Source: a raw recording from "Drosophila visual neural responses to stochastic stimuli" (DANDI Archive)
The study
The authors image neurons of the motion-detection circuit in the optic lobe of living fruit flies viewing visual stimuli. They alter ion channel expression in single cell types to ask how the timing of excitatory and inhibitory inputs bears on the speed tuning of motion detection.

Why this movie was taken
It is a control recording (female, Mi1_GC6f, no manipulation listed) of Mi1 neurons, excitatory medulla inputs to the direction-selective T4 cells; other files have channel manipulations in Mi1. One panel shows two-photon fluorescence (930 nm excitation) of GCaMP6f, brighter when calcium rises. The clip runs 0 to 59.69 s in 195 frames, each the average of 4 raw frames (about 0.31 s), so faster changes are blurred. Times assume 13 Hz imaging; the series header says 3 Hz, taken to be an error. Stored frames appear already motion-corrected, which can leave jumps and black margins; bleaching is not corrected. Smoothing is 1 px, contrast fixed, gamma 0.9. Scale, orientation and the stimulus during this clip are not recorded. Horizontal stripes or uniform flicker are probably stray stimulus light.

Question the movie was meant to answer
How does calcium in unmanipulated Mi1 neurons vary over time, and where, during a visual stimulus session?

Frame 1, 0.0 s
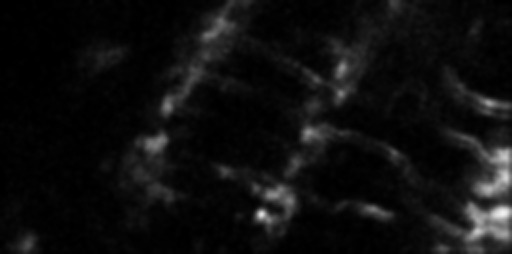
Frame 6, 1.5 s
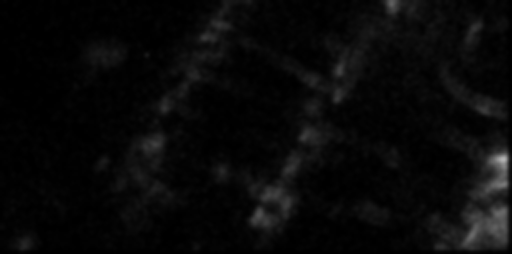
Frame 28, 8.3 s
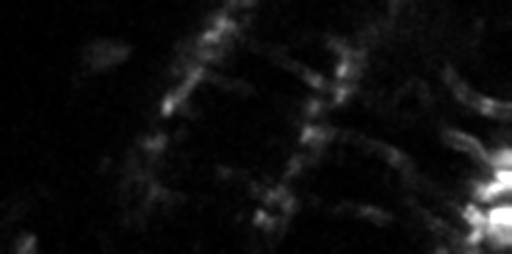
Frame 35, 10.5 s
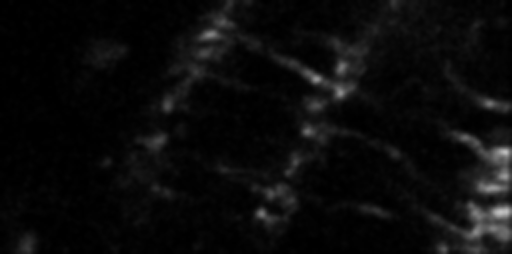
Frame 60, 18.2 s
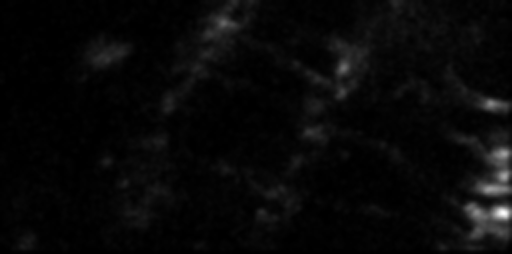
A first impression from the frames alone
Groups of columns brighten in a similar order within each roughly 10 s cycle, as if one stimulus sequence were repeating. Folding the noted times at about 10 s gives more than a shared low. The bands are low near 6.5, 16.9, 27, 35-36, 46 and 56 s. Upper columns tend to lead after each low (8.3-8.9, 17.5-18.5, weakly 27.7, 37.2-38.2, 47.1-48.6, 56.9-57.8 s). A broad rise including the lower columns follows (0, 9.8-10.2, 20.0-20.3, about 30, 41.2, 50.8 s). Middle columns then rise about 3 s later (3.1, 13.8, 23.1, 33.5, 43.4 s, weaker near 53.2 s). The order upper, lower, middle does not step steadily along the band, so a simple wave travelling across neighbouring Mi1 cells fits poorly. A repeated spatial stimulus is the likelier explanation (inference). Exceptions such as the lower-column peak at 54.5 s and the upper peak at 29.8 s would then measure cycle-to-cycle variability of Mi1 in an unmanipulated fly. I chose the times after seeing the data, so the folding could flatter the pattern.

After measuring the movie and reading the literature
Fly visual cells follow a ten-second stimulus cycle
In this fly, groups of visual neurons brighten and dim about every 10 seconds, the upper columns tending to lead, and one other fly recorded at the same point of its session shows matching fast events, so the rhythm most likely comes from the picture shown and not from the cells.

Mi1 neurons carry brightness-increment signals from each point of the fly's view to the T4 motion detectors. The first reader saw groups of Mi1 columns brighten in a similar order about every 10 s and proposed a repeating stimulus sequence. The direct tests, aligning to the stimulus file and recording in darkness, cannot be run here.

The rhythm is real. The best period is 10.0-10.1 s (p=0.03), and cycles correlate at 0.52 (p=0.002), still 0.49 with dark pixels subtracted.

The order is only partly there. The pattern between groups repeats (p=0.009), and the first upper group precedes the middle one in 5 of 5 whole cycles. But the upper-lower difference does not pass on its own (p=0.105), and middle against lower does not repeat at all (p=0.38). Two timing measures disagree on which of those is earlier. The 'upper, lower, middle' sequence is therefore not established, and the argument against a moving pattern that rests on it is weak.

The source is most likely the visual stimulus. Spectral fits find the cycle in 4 of 5 other flies, but the stricter repeat test passes in 3 of 5; control 640 fails both. One fly, 414, was clipped over the same raw frames. Its fast signal matches this one at lag 0, first of 195 shifts (r=0.53), and the true cycle pairing is first of 720. Both ranks survive two corrections for dark-pixel light. This is one pair, and stray light from the screen would also be simultaneous. Its amplitude in this movie is about 1% of the signal, and differences between columns also match, barely above chance. The averaging of four raw frames blurs fast events but could not create a 10 s cycle; the 60 s excerpt limits us to six cycles.

What repeats seems to be a slow envelope. Matched cycles in the two flies correlate at 0.48-0.55, different cycles within one fly at 0.22-0.24. Against this, a regressed version gives near equality in this fly (0.34 against 0.32), so an identical repeat with added variation is not excluded. Since cycles differ partly in the same way in another fly, the 'exceptions' cannot be read as Mi1 variability; the 54.5 s peak itself has only a weak counterpart in 414.

Seen: the period, an upper-leading tendency, one zero-lag match. Inferred: that the stimulus, perhaps contrast, alternates. The source paper could not be opened. Mi1 responses to noise are known (PMC13211874). This is ordinary stimulus following, so I score it low.

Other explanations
1. One identical sequence repeating every 10 s (reader's version): about 18%. Matched cycles between flies resemble each other about twice as much as different cycles within a fly, but within-fly similarity is not zero and the regressed comparison is close to a tie (0.34 vs 0.32 in 179; 0.14 in 414).
2. Intrinsic Mi1 oscillation or travelling wave: about 3%. Zero-lag fast match in one pair argues against it; one pair cannot exclude chance wholly.
3. Stray stimulus light: it would also give a zero-lag match, so it is a serious rival for that test. Under 4% as the main cause: dark pixels vary about 1% as much as bright structures in 179, the match survives subtraction, and columns have different phases. It might add to the match in 414, whose dark-pixel SD is 0.006 against 0.052. Even this rival would mean a 10 s stimulus.
4. Motion or motion correction: common motion across two flies at zero lag is implausible; different columns follow different courses.
5. Chosen-after-the-fact times: rejected for the period; accepted for upper-lower-middle.
6. Exceptions as Mi1 variability: not supported, because cycles differ in part in the same way in another fly. The specific 54.5 s peak has only a weak counterpart in 414 (largest near 53.5 s), so its cause is open.

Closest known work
Nearest opened: PMC13211874: two-photon GCaMP6f in Mi1, responses to full-field flashes and to ternary noise bars updated at 20 Hz for 500 s, used for receptive fields. Same: Mi1 calcium driven by noise stimuli. Different: the passages read give no 10 s cycle, column order or match between flies. What is left as new is only the recovery of a 10 s stimulus timing from this deposit, which is not new biology.
PMC4663970 (opened, keyword passages): models of motion estimation that mention Mi1; no such result.
PMC9474608 (source), PMC4243710, PMC7003801, PMC5606228: tried, not in the collection; nothing claimed from them. PMC10752861: abstract only, a contrast gain control model.

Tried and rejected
A 60 s stimulus repeat: 179 and 414 both seemed to match 3262 at a 23.4 s lag, but it was marginal and vanished after regressing dark pixels. 853 with 2863 at short overlap: 0.22. Other fly pairs: no fast match above the null apart from that marginal one; even the 179-414 peak (0.53) lies just below the 95% level (0.55) of a null that searches all lags down to 90-frame overlap, though lag 0 was fixed in advance by the shared frame numbers. First ROI script failed on array size, rerun.

